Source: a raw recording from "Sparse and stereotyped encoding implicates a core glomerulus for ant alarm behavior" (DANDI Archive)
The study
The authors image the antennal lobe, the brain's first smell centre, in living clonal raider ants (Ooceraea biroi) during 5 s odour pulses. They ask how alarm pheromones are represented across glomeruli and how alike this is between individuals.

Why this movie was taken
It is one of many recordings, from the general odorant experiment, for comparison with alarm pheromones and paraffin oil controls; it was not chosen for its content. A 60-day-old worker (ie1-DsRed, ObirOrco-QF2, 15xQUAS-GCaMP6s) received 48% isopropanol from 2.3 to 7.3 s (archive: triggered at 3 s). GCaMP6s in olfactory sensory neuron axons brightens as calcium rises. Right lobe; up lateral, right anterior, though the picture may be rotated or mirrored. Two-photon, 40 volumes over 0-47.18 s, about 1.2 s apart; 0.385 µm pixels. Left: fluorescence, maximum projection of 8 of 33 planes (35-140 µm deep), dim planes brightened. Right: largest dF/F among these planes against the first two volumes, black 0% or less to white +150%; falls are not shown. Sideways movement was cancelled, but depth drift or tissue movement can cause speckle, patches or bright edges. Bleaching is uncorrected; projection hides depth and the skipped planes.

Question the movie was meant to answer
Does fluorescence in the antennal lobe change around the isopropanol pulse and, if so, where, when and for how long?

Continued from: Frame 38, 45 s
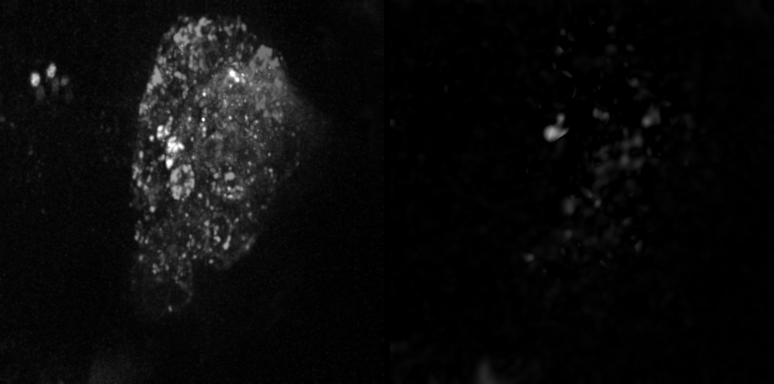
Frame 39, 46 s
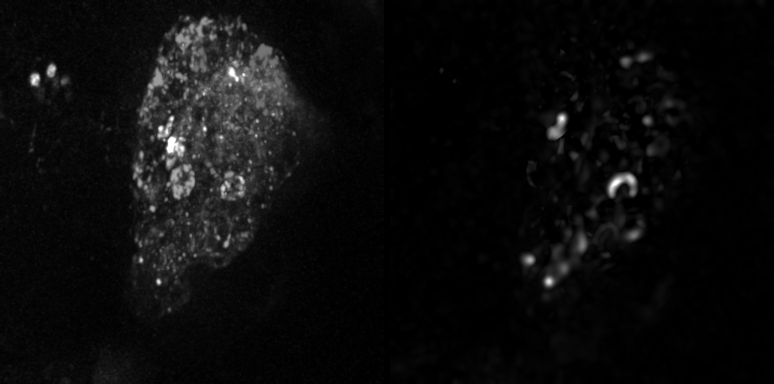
The antennal lobe probably shifts in depth a fifth time, about 39 s after isopropanol and one volume after the last return. The anterior-medial crescent reappears, brighter than before, as the axon endings beneath it again form a ring around a dark centre. Calcium entry could brighten that rim, but its repeated loss and return together with the ring's anatomy favours a glomerular border re-entering the sampled planes.

Elsewhere, patches rise together toward the medial end, where the faint outline thins and a bright speck appears in the fluorescence. The rounded glomerulus keeps its rim, so the shift is uneven. In the posterior pair, the lateral spot rebounds as its medial partner dims slightly, again tracking movement better than calcium decay.

The site of the anterior patch stays weak through this shift, apart from one small spot, as in the earlier ones. Movement of this kind therefore does not readily reproduce the signal that built late in the pulse, which remains the best isopropanol candidate.

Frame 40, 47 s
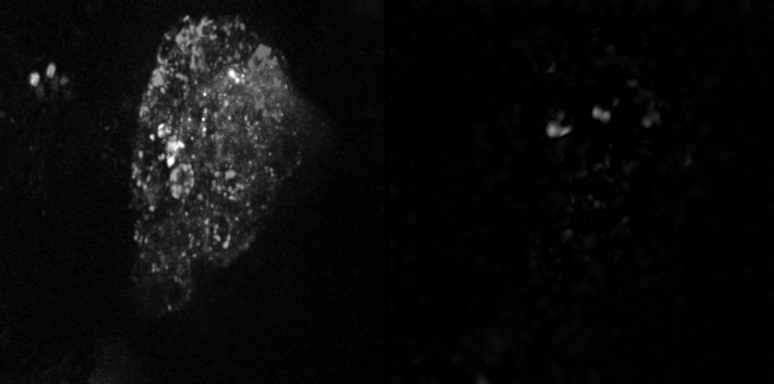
The antennal lobe probably swings back from its fifth depth excursion in the recording's final volume, 40 s after isopropanol. The anterior-medial crescent and the patches toward the medial end vanish together, while the ring of axon endings beneath the crescent breaks into clumps and the medial end regains its faint outline. GCaMP6s clearance would not normally erase so many signals in about 1 s or redraw the anatomy.

Most of the lobe is now near or below its starting fluorescence, though bleaching may hide weak rises. In the posterior pair, the lateral spot nearly disappears and the medial one persists, dimmer, with an extension on its anterior side. A double patch in the lateral lobe, faint at 45 s, brightens, much too late to tie to the odour.

The anterior patch that built late in the pulse, outlasted it and faded by about 20 s is a probable isopropanol response, because these excursions did not bring it back. No lasting lobe-wide activation can be separated from movement.

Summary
In the antennal lobe, olfactory sensory axons end in glomeruli, in insects generally sorted by odorant receptor. Odour-driven spikes bring calcium into the terminals, which release transmitter, and GCaMP6s reports that calcium with a lag. The lobe showed no coherent response at rest (0 s). The axon endings had already begun to shift at 1 s, and at 2 s anatomy and dF/F changed together, probably because the lobe moved in depth; both largely recovered by 4 s. Terminals on the posterior edge then brightened abruptly at 5 s. A compact anterior patch built up at 6–7 s, peaked at 10 s with fluorescence about 70% above the start, and faded step by step to about a fifth of its peak dF/F by 19 s. This is the best sign of isopropanol input. Further probable excursions at 21, 38, 44 and 46 s redrew the rounded glomerulus, an anterior-medial ring or the lobe's medial end, while arcs and patches came and went too fast for GCaMP6s. By 47 s little dF/F remained above baseline, but part of the posterior signal persisted.

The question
Probably yes, but locally. The anterior patch is the strongest candidate: it begins about 3 s into the pulse, peaks about 2.5 s after it and is mostly gone some 12 s after it. Three findings favour calcium over movement. The excursions at 2, 21, 38, 44 and 46 s do not reproduce it; it is strongest when the anatomy looks most like the first volume; and in a second isopropanol recording from the same ant, the same place rises at about 5–7 s, peaks at about 7–8 s and fades over the next 10 s or so. A weak medial pair on the posterior edge and the early lateral part of the posterior signal follow a similar rise and fall here, but are less certain. The main posterior spot steps up during the pulse and then stays flat to the end, and it does not repeat in the second recording, so it cannot be counted as an odour response. From about 34 s a much smaller spot lies within the anterior patch's place, without the patch itself returning. The 2 s signal is mainly movement. No lobe-wide response can be separated from movement; falls, skipped planes and bleaching limit what can be excluded. Two isopropanol recordings from other ants, which moved much more in the volumes checked, did not settle whether the patch is shared between individuals, and no paraffin oil control was available.

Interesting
1. The brain probably makes repeated, reversible movements, most clearly at 2, 21, 38 and 44 s. I am fairly sure of movement, unsure of its cause. The first had begun by 1 s, before the odour, and the later ones need no pulse, so muscle contraction or haemolymph pumping are likely drivers. Yet two other recordings from this ant also shift within about 3 s of pulse onset, so the airflow switch could contribute. Faster imaging with a stable red label, body video and blank air pulses would test this.

2. Some glomeruli have a bright rim and dark centre: the rounded one at 0 and 47 s, and the ring at 38 s. Sensory axons may end mainly in the outer layer, as has been described in honeybees, leaving the core to other neurites. I am moderately sure; the projection could mislead. A high-resolution stack with projection neurons and synapses co-labelled would test it.

3. The posterior pair stays raised long after the pulse, its medial spot very steadily while its lateral one flickers. A depth offset or local tissue change is the likelier cause. Lasting terminal calcium is not impossible: in the same ant, ethylpyrazine brightens a site overlapping or next to the anterior patch and it stays bright to the end of that recording. Repeated odour and paraffin oil trials, analysed in registered three-dimensional volumes with a calcium-insensitive label in the same axons, would separate them.

